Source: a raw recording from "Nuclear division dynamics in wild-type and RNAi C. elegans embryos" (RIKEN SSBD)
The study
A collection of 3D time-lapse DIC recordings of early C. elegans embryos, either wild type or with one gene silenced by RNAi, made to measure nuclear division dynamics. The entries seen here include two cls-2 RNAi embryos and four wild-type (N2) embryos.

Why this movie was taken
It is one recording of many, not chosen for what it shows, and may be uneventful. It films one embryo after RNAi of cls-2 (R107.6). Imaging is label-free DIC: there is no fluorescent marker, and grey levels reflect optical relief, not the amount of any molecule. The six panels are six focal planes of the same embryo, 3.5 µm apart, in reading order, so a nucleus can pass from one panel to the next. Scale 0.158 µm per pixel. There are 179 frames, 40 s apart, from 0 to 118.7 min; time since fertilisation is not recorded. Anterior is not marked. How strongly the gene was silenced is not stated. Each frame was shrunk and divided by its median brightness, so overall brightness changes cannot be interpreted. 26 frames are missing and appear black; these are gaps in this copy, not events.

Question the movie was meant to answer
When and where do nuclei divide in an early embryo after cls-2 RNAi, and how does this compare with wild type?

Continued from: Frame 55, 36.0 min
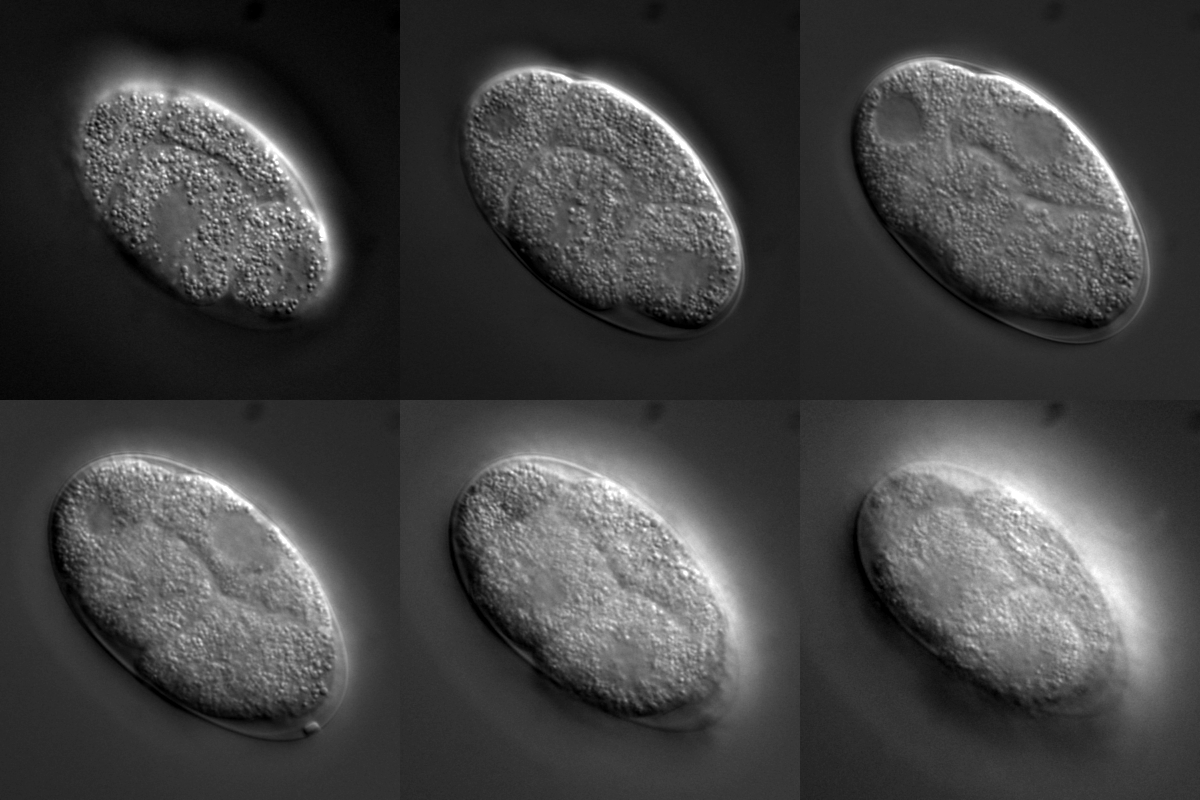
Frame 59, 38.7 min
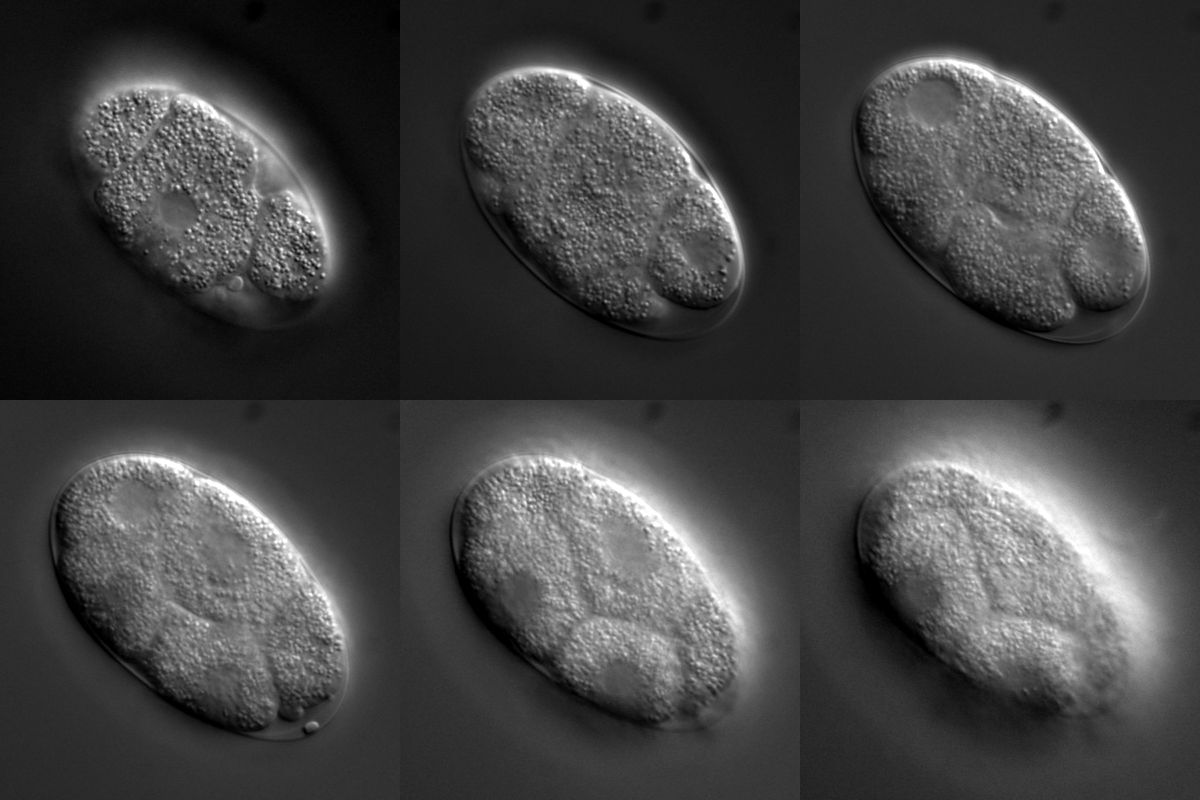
ABa and ABp have finished separating their chromosomes and their daughters are rebuilding nuclei, so the embryo is probably at the six-cell stage. ABp's upper daughter condenses a broad, irregular clearing into a compact round nucleus by 38.7 min; its lower daughter sits beneath, with its own nucleus and an arched border clear from 37.3 min. ABa's two nuclei also lie at different depths, the upper one nearer the anterior pole, supporting the skewed, through-depth divisions inferred earlier. Each of these daughters shows one main nucleus.

ABa's upper daughter rounds up at the anterior pole between deepening clefts on both sides, probably because cortical tension stays high just after its cytokinesis. ABp's upper daughter spreads across the uppermost plane, probably covering EMS, which loses its border there.

EMS keeps a crisp, round nucleus at 36.7 min, but its outline then softens as granules appear around and across it. EMS is probably entering mitosis, though a shift in depth could look similar. P2, at the opposite pole, keeps a round nucleus at mid-depth, so it lags EMS.

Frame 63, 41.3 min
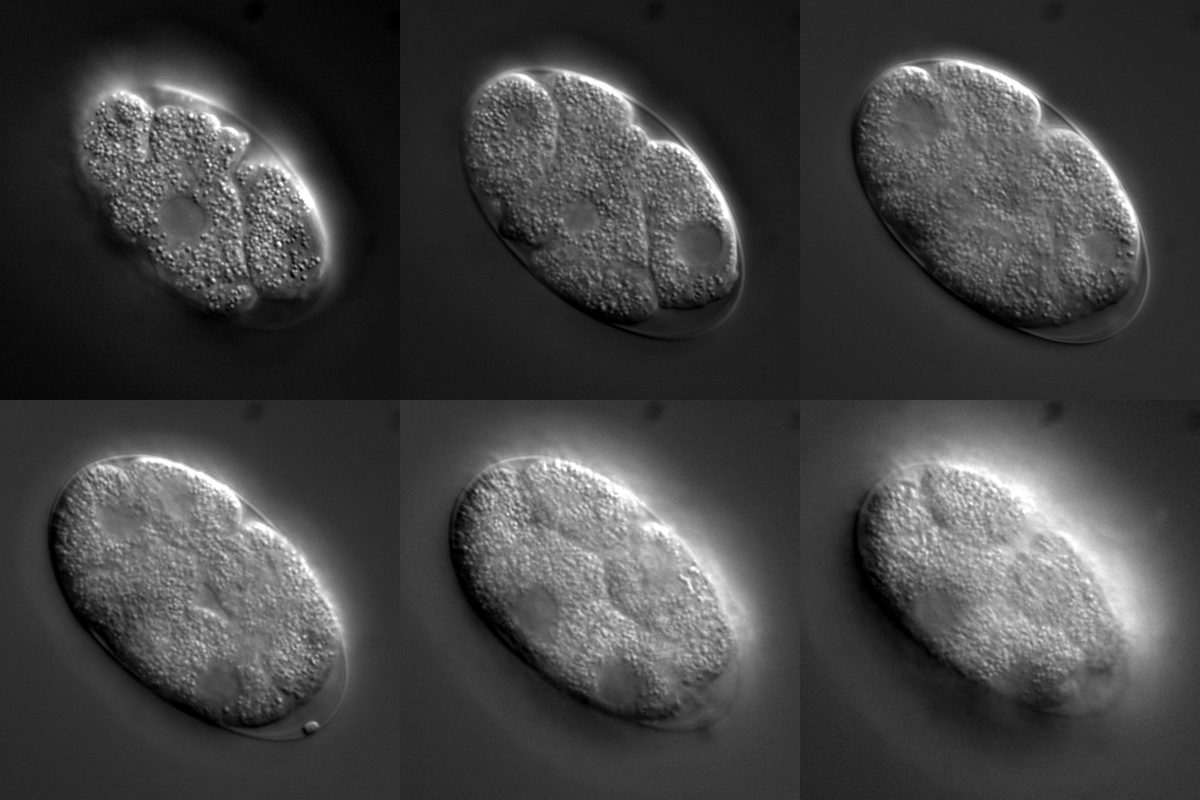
EMS is dividing about 3–4 min after the AB cells, taking the embryo to roughly the seven-cell stage. EMS's remaining nuclear outline breaks up between 38.7 and 39.3 min. From 40.0 min a cleft cuts its ventral side, and by 41.3 min borders in the deeper planes separate an anterior cell, probably MS, from a posterior one, probably E. Both cells lie along the long axis, as in wild type, where P2 and Wnt signalling help orient EMS's spindle. Chromosome segregation and complete furrow closure are still unresolved.

P2 keeps a round nucleus near the posterior pole at mid-depth, so it is not yet in mitosis, and from 40 min its border with ABp's upper daughter sharpens in the top planes. At the other pole, ABa's upper daughter extends along the anterior ventral side in the upper planes, with its own round nucleus one plane down.

The four AB daughters are in interphase. ABp's upper nucleus swells and now reaches the second plane, consistent with import. No extra nuclei are evident.

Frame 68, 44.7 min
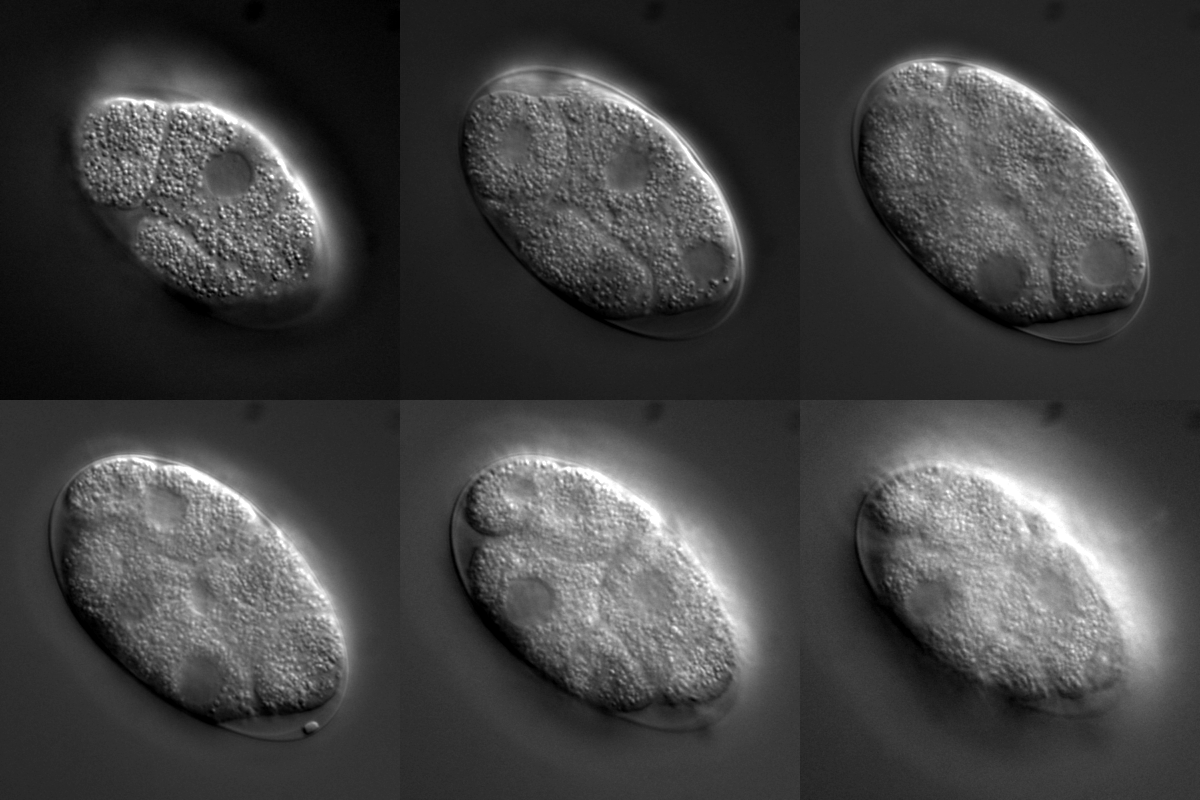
P2 divides, about 4 min after EMS, bringing the embryo to eight cells. Its nucleus, at the posterior pole, is lost between 42.0 and 43.3 min, when a cleft notches the pole. By 44.0–44.7 min two nuclei replace it: one in the upper planes, probably C, and a smaller one deep at the posterior tip, probably P3. The germline founder therefore keeps dividing unequally and last, as in wild type. Borders between MS and E persist after 42.0 min, and nuclei return in both, so EMS cytokinesis held.

From 42.7 min the upper cells shift together. ABp's upper daughter carries its nucleus about 8 µm toward the ventral side and spreads over ABa's upper daughter, whose border leaves the top plane by 44.0 min. On the dorsal side, ABa's lower daughter emerges into the upper planes as its nucleus climbs from the fifth plane to the third. This pattern suggests a partial roll around the long axis inside the eggshell; ABp's deep nucleus shifts less, so cells may also be sliding past one another. Cortical flows and changing contact tension could drive either, and compressed wild-type embryos can also turn.

Ventral clefts flatten as contacts spread, and the AB daughters stay in interphase.

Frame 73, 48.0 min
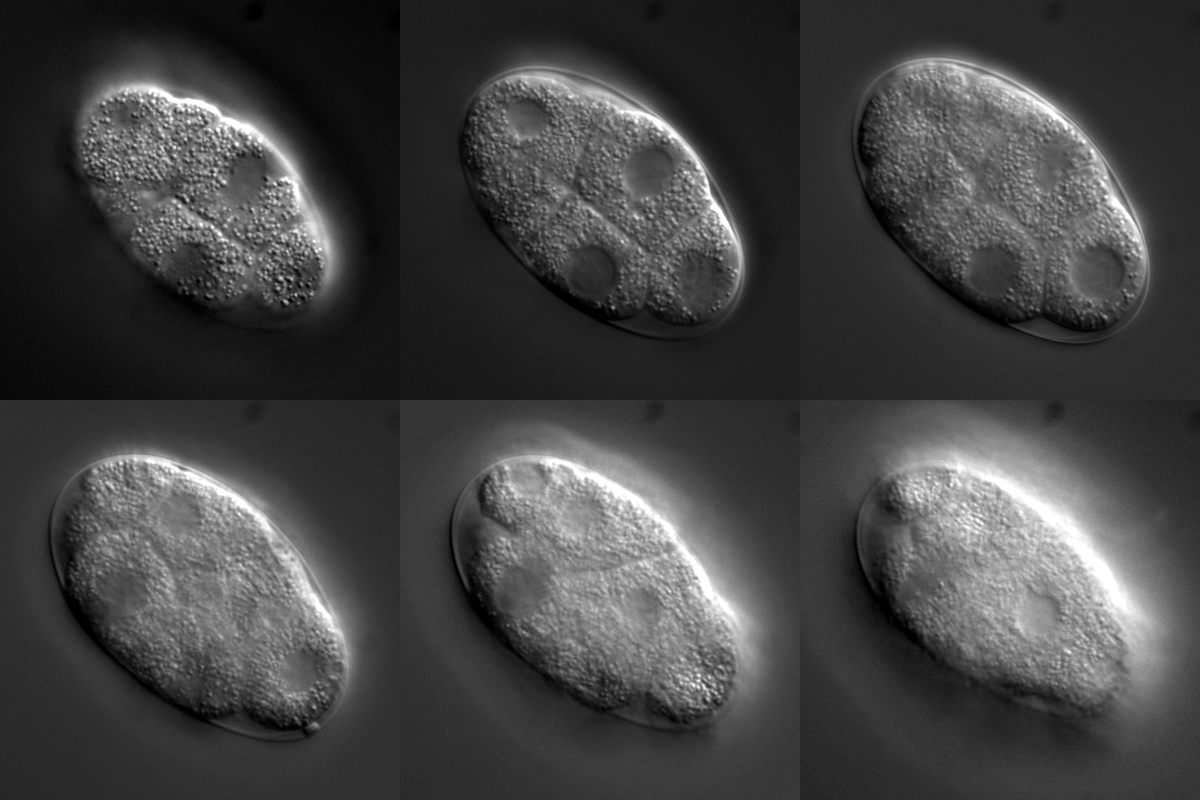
The eight-cell embryo continues its partial roll inside the eggshell. Nuclei on the originally dorsal side rise: that of ABa's lower daughter moves from mid-depth into the upper two planes, mostly between 45.3 and 46.7 min, and that of ABp's lower daughter leaves the deepest plane for mid-depth. On the opposite flank, ABp's upper nucleus begins to sink and probable MS reaches the lowest plane by 48.0 min. These opposing movements strengthen the roll interpretation and rule out simple focal drift. Cortical actomyosin flow may drive it, but passive turning remains possible.

The border that appears beside ABp's upper daughter from 45.3 min is probably a neighbouring AB cell coming into view. It is not a new cleavage, because both nuclei stay intact and single.

The nucleus nearest the polar body, in ABa's upper daughter, grows and now spans three planes, as interphase import would predict. Cells bulge and their outer clefts deepen, probably through changing cortical tension. No mitosis is clear. Eight nuclei can be placed: four AB daughters, MS and E deep on the ventral side, C near the top toward the posterior, and a small P3 nucleus at the posterior pole.

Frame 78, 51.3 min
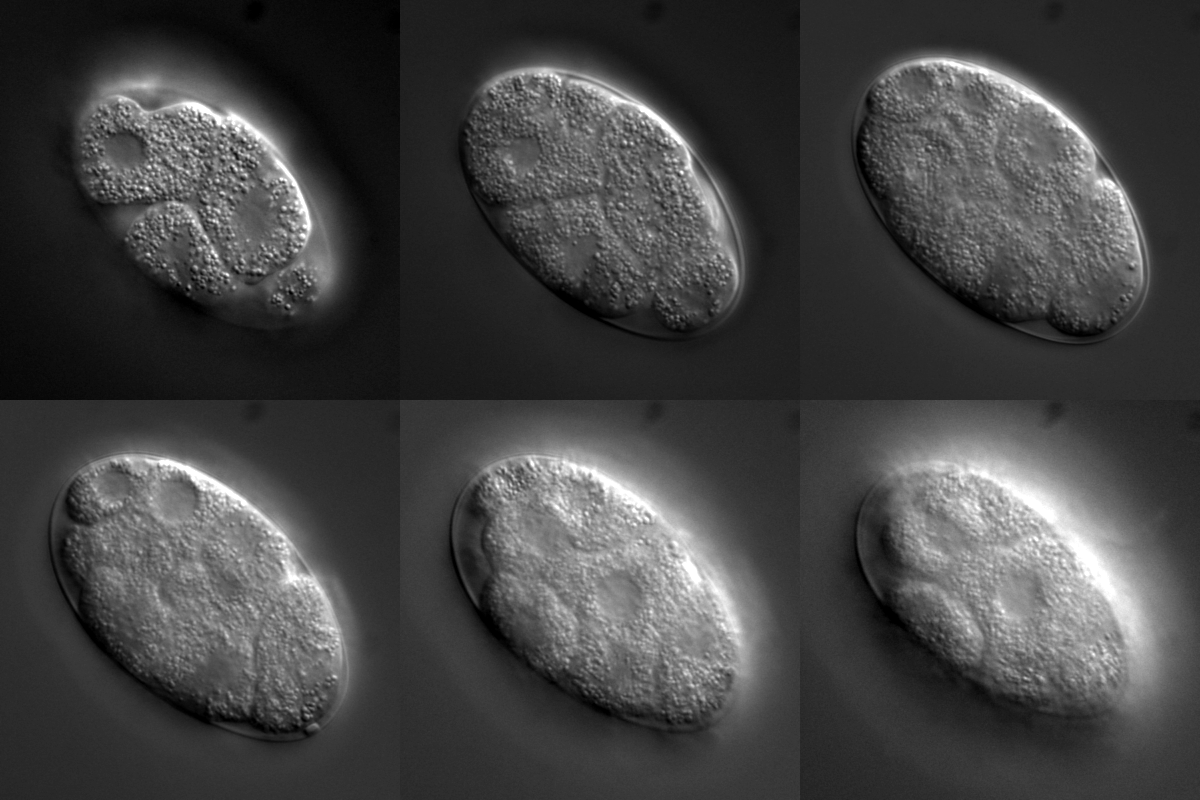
The four AB daughters are entering mitosis nearly together, about 15 min after their previous anaphase. Their large round nuclei lose their outlines between about 49.3 and 50.7 min, leaving irregular clearings as expected when envelopes break down. From 50.0 to 51.3 min, the uppermost cell lengthens toward the polar-body end and spreads over its anterior neighbour. That neighbour also lengthens, across the embryo, while another AB cell bulges into the deepest planes. These shapes suggest that spindles are elongating into anaphase, but no completed cleavage is clear.

Four other nuclei stay round: probably MS deep in the middle, and E, C and P3 toward the posterior. AB synchrony and the slower cycles of the other lineages match the wild-type order.

C's nucleus rises into the uppermost plane, so the roll probably continues, though AB elongation may also push it. Chromosome segregation remains unresolved.

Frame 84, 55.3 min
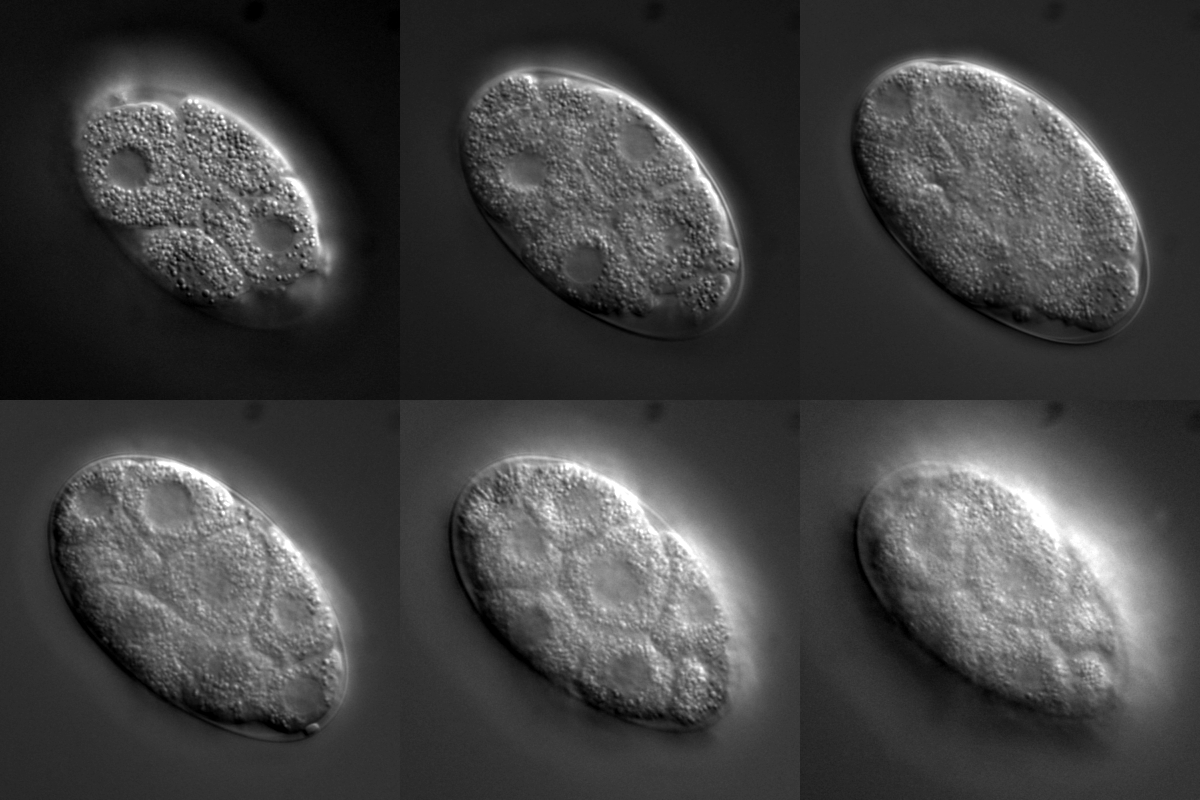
The AB lineage has completed its third round of division, taking the embryo to about twelve cells. Across the planes I count roughly twelve single nuclei, matching eight AB descendants plus MS, E, C and P3, though the names of individual AB cells are tentative. The long uppermost AB cell splits along the egg axis: the irregular clearing at its anterior end condenses into a crisp nucleus by 53.3 min, while another appears posterior to it, one plane deeper; these are probably sisters. Other AB daughters also rebuild nuclei, near the anterior pole and at depth. Clefts around the uppermost cells deepen up to 54.0 min and are shallower by 55.3 min, probably as cortical tension falls and contacts spread.

C, uppermost toward the posterior, keeps a crisp round nucleus throughout. Probable MS, deep in the middle, rounds up with a large nucleus ringed by granules. It may be approaching mitosis, but its envelope has not clearly broken down. No binucleate cell is obvious, so cytokinesis again succeeded; small segregation errors would escape DIC.

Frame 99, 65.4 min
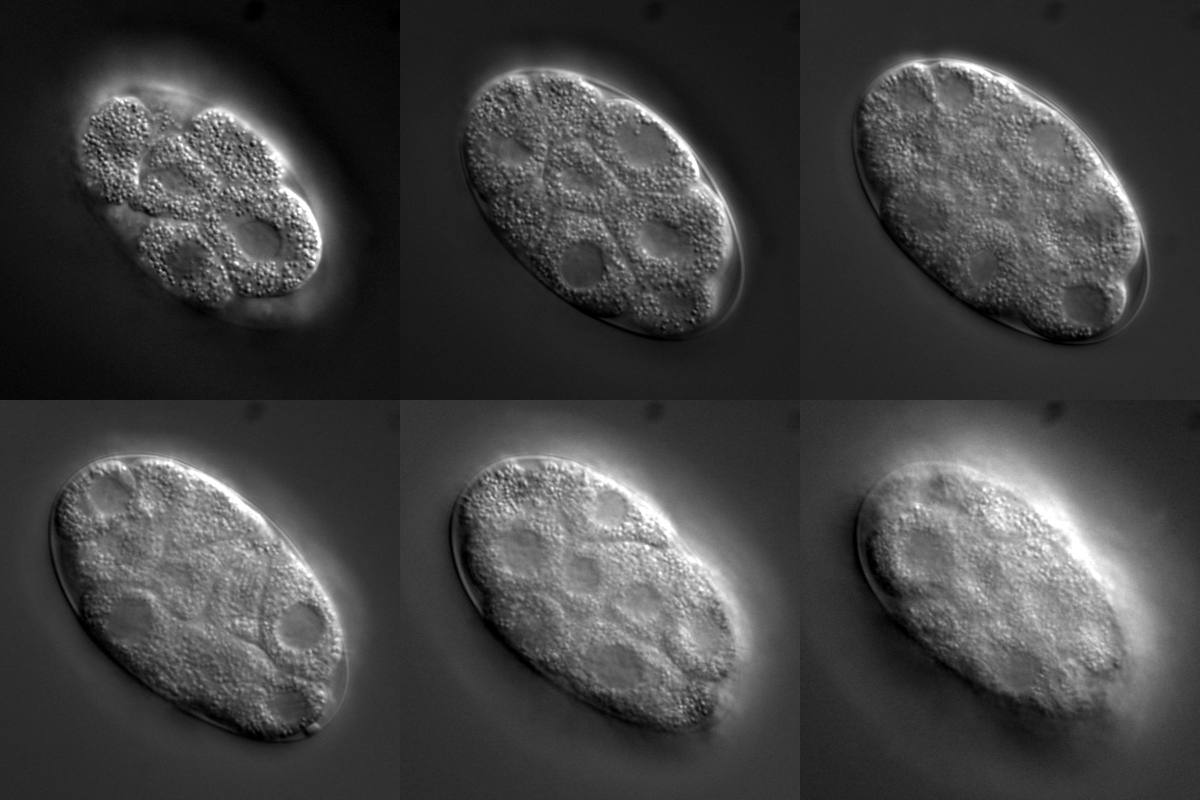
The slower-cycling lineages are now dividing while the AB cells remain in interphase, bringing the embryo to roughly fifteen cells. Probable MS and, behind it, probable E lose their large nuclei together between 56.7 and 58.0 min. Two smaller nuclei lie along the long axis in place of MS by 62.0 min and persist, so it has probably divided into MSa and MSp. E's region also regains two nuclei in the posterior, probably Ea and Ep. The deep flank cleft at 58–59 min probably separates the MS and E products and later shallows.

The uppermost posterior cell follows about 3 min later: its nucleus is lost by 61.3 min, its clearing stretches at 62.0–62.7 min, a border appears by 63.3 min, and two nuclei are present by 65.4 min. Its position and lone division identify it as C.

AB nuclei enlarge but stay intact about 15 min after their last envelope breakdown, consistent with gradually lengthening cycles. One anterior AB cell has a smaller smooth lobe, about 3 µm across, against its nucleus from 56.7 to 63.3 min. It may be a micronucleus, like the earlier extra spheres, or a centrosome region, so mild segregation errors remain possible although every cleavage is completed.

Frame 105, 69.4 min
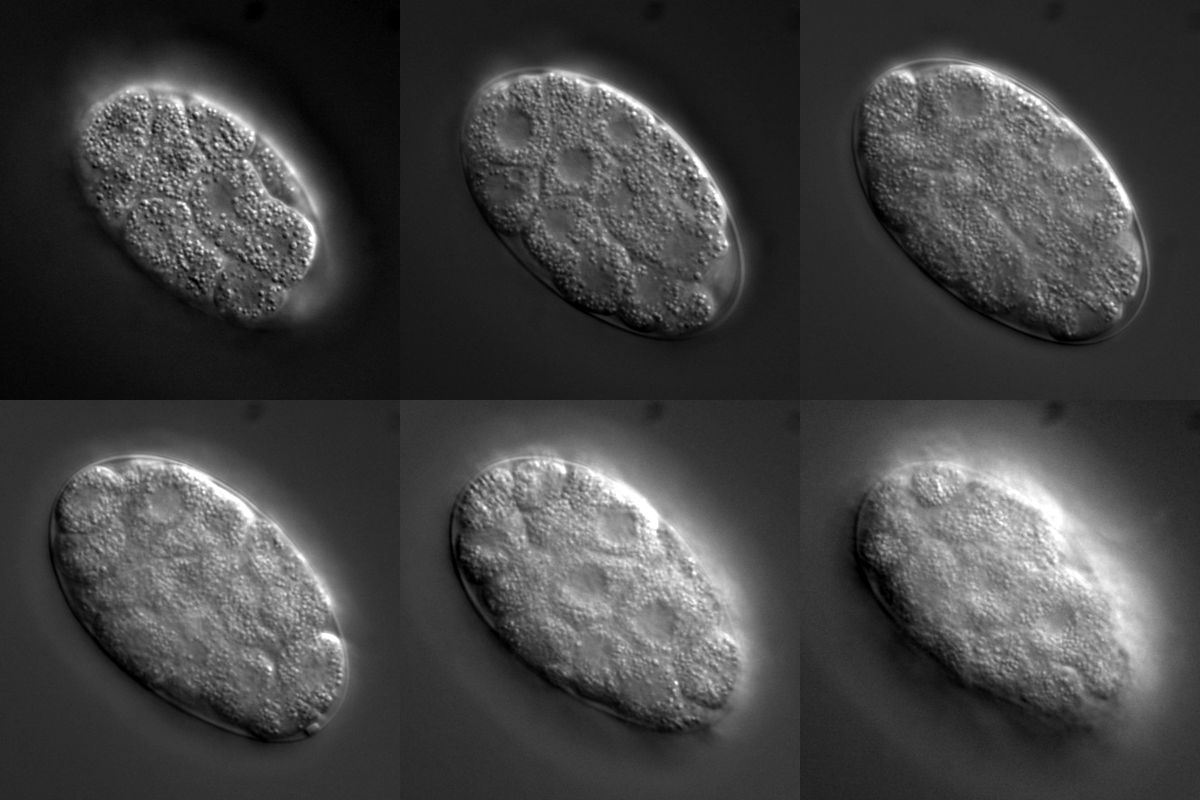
The AB lineage is starting its fourth round of division, about 18 min after the previous envelope breakdown, against roughly 15 min before. This fits the gradual lengthening of the cycle. Large nuclei toward the polar-body end blur from 66.7 min and are lost from the middle planes by 68.7 min. A large deep nucleus near the opposite end also fades by 67.4 min, so this wave spans the embryo.

Rounded cells then change shape. By 69.4 min two uppermost cells have become elongated or lobed, with indentations probably marking cleavage furrows. Complete closure is not yet shown.

Several round nuclei remain, including two centrally in the fifth plane, probably MSa and MSp, and two nearer the top, possibly the C daughters. Lineage-specific timing therefore persists. A small granular lobe appears at the posterior end in the deepest plane by 69.4 min; it could be an AB daughter or an early product of P3. Cleavage machinery still appears active, but chromosome segregation remains unresolved.

